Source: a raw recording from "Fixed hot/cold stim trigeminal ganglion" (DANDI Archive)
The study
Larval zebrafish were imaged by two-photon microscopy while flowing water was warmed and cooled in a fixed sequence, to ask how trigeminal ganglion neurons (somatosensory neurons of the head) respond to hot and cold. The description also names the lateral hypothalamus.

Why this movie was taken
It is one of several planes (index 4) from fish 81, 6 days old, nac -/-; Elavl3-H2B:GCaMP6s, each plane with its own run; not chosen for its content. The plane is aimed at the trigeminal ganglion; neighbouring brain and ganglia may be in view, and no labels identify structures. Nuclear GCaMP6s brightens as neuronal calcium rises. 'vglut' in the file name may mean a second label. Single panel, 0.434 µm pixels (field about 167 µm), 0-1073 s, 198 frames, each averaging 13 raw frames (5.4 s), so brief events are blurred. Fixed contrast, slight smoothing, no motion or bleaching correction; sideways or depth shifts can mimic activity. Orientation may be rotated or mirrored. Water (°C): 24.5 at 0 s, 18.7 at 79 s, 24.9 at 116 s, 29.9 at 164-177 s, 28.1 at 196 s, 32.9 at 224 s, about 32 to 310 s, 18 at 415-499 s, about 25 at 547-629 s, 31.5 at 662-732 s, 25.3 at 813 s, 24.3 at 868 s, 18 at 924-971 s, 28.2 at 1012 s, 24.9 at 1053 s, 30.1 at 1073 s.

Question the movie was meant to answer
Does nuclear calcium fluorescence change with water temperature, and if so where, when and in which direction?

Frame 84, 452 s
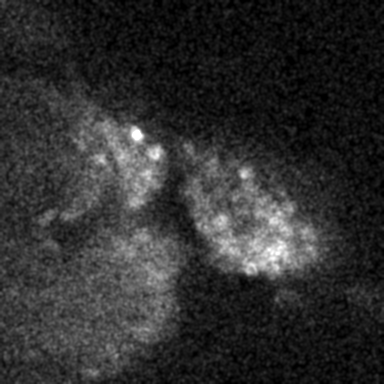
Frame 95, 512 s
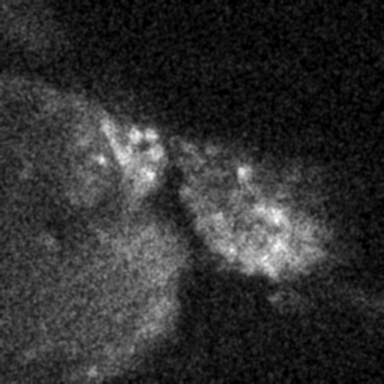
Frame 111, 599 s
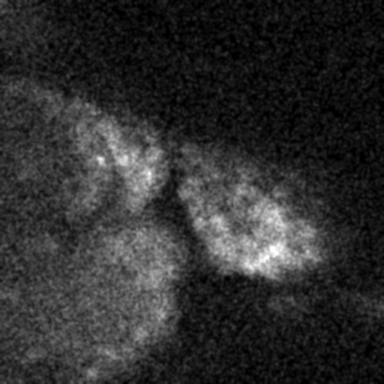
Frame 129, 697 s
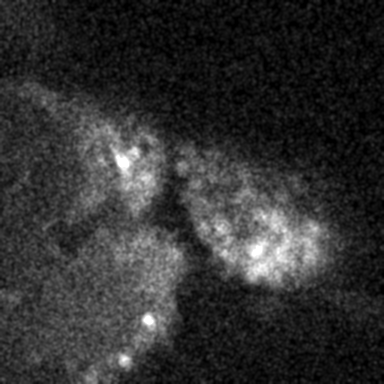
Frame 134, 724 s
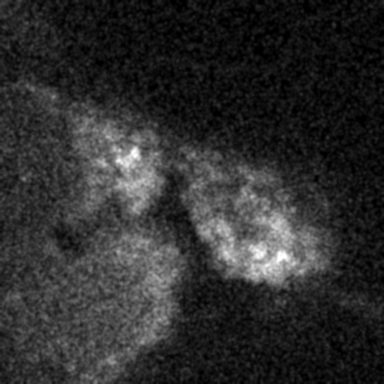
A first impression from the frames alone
A trigeminal neuron is recruited only after cold has settled, outlasts the cold, and responds more strongly the second time. Frames: the nucleus appears by about 452 s, roughly half a minute into the first 18 °C hold, stays bright to about 528 s and is gone by 545 s. It reappears at about 948 s in the second hold, becomes brilliant, peaks at 986-991 s when rewarming has already begun, and is gone by 1013 s. It is not evident in the first brief dip to 18.7 °C. A delayed onset that needs cold duration and carries over into rewarming fits neither a rate detector nor a simple absolute-cold detector. Inference: slow recruitment of a deep-cold or noxious-cold neuron, with stronger firing or sensitisation on repetition. A boost from fast rewarming is an alternative, and temperature-locked depth drift could produce the same timing.

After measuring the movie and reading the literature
One head sensory neuron brightens during long cold
One nerve cell at the edge of a zebrafish larva's head sensory ganglion brightened in both long cold spells but not in a short one and stayed bright into rewarming, yet tissue movement spoils the timing of its first start, so slow recruitment by cold and sensitisation remain untested.

Two tests the finding most needs could not be run: a calcium-free reference and cold steps of varied length. A third, checking the plane's depth, went partly against it. What remains is one neuron in one fish.

At the outer edge of the trigeminal ganglion, 6.8 µm from a neuron that fires during cooling, one nucleus brightens in 2 of 2 long cold holds and not in the single short dip to 18.7 °C. Its contrast is 0.66 at 484 s and about 0.7 at 964-980 s, against 0.10 ± 0.04 (never above 0.19) in 123 warm frames. By fixed rules it is 1 of 82 trigeminal-side spots in six movies, and 1 of the 8 clearly responding in both cold periods; none of the five other movies has one. The adjacent plane was not available.

Using the texture of the rest of the ganglion as a depth gauge, warm frames closest in depth show the cell dim at every peak (mean 0.10-0.13), and it falls from 0.63 to 0.13 within 1002-1013 s at nearly constant texture. Drift alone therefore fails, although matches are imperfect.

Drift does spoil the first onset. Over 425-479 s texture changes in step with the cell's appearance (0.66 to 0.97), and the preceding plane has no close match elsewhere. The second hold is steadier, but there the cell is faintly up at 22 °C by 887 s before its strong rise at 948-964 s. That rise is compatible with slow recruitment, in 1 of 2 holds. The dip was also less cold than the holds, so depth of cold and duration are not separated.

Carry-over stands in 2 of 2 holds: half-off comes 11 and 22 s after that of a tonic cold cell in the same frames. Slow nuclear indicator and clipping may contribute.

Sensitisation is not shown. The core is clipped in the second hold. On the unclipped flank the second response is only about 14% larger at 18 °C (0.57 against 0.50), then grows to 0.76 as rewarming starts, with ganglion sharpness unchanged. In hold 1 the flank on rewarming was 0.36, so that gain appears in 1 of 2 trials. This rewarming gain also counts against my plain cold-detector reading, as do the faint signal at 22 °C and the dip at 501 s in steady cold.

The record describes no single cells and no source paper was found. Sustained cold firing in mouse cold nociceptors (PMC5492152) is the nearest opened result. What is left as new is the zebrafish setting and an unproven lag. Seen: cold-linked brightening with carry-over in one cell. Untested: cause and mechanism.

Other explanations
1. Depth drift alone. For: texture moves with hold-1 onset and mildly with hold 2. Against: the eight best warm matches at each peak frame average 0.10-0.13; texture regression predicts 0.12 at both peaks; 0.63 to 0.13 within 1002-1013 s at nearly unchanged texture. Matches are imperfect (0.86-0.91). Likelihood 0.07.
2. True slow recruitment needing cold duration. For: hold 2, depth-steadier, reaches strong signal only 953-964 s; no dip response. Against: usable in only 1 of 2 holds, low signal before the hold, dip was also warmer (18.7 vs 18.0 °C). Likelihood 0.25.
3. Sensitisation. For: flank 0.57 vs 0.50. Against: one repeat, hold-1 focus shifting, small difference at 18 °C. Likelihood 0.08.
4. Rewarming boost after cold. For: flank 0.57 to 0.76 with unchanged ganglion sharpness; small hold-1 rebound, 0.39 to 0.51. Against: hold-1 rebound stays below its cold peak; no response to dip rewarming; plane shifts several px sideways then. Likelihood 0.3 as a contributor, overlapping with others.
5. Spill from the ramp cell. Against: it is dim (about 0.17-0.2) when A is brightest. Under 0.05.

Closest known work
Nearest opened: PMC5492152 (passages), mouse skin cold nociceptors; TRPM8-bearing C fibres give sustained firing, over 84% of spikes at 16-60 s of cold when temperature changes slowly. Same: late, sustained cold response. Differs: mouse fibres; no carry-over into rewarming in the passages read. Left as new: only the larval zebrafish setting, plus the unproven lag and rewarming gain.
PMC7758484 (opened): corneal low-background, high-threshold cold receptors needing drops above 4 °C. Same: high-threshold trigeminal cold class. Differs: no delay or carry-over described there.
PMC5106201 (opened): mouse DRG GCaMP, cold-only neurons; no slow class in passages read.
PMC13588332 (opened): mouse DRG GCaMP, brief acetone cold; peak response only.
PMC4244806 (opened): nuclear GCaMP3, about 2x slower than cytosolic, half-off about 2.2 s; H2B form not characterised there.
Other search hits not opened; no zebrafish trigeminal cold-imaging paper surfaced.

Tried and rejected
Drift-only; ramp-cell spill; core brightness as size measure, clipped, replaced by flank profile. Trace-template search in five other movies finds the cell itself but assumes identical timing, so a rule-based count replaced it (a check was the same count, output cut short). Processing: 13-frame averaging (5.4 s) cannot make 30-80 s events but limits timing; 1.2 px smoothing spreads the flank; fixed contrast clips the core in trial 2 and flattens its true peak; a single plane without depth correction can, and in hold 1 probably did, shape the onset. Texture itself contains GCaMP signal, so it is an imperfect depth gauge.

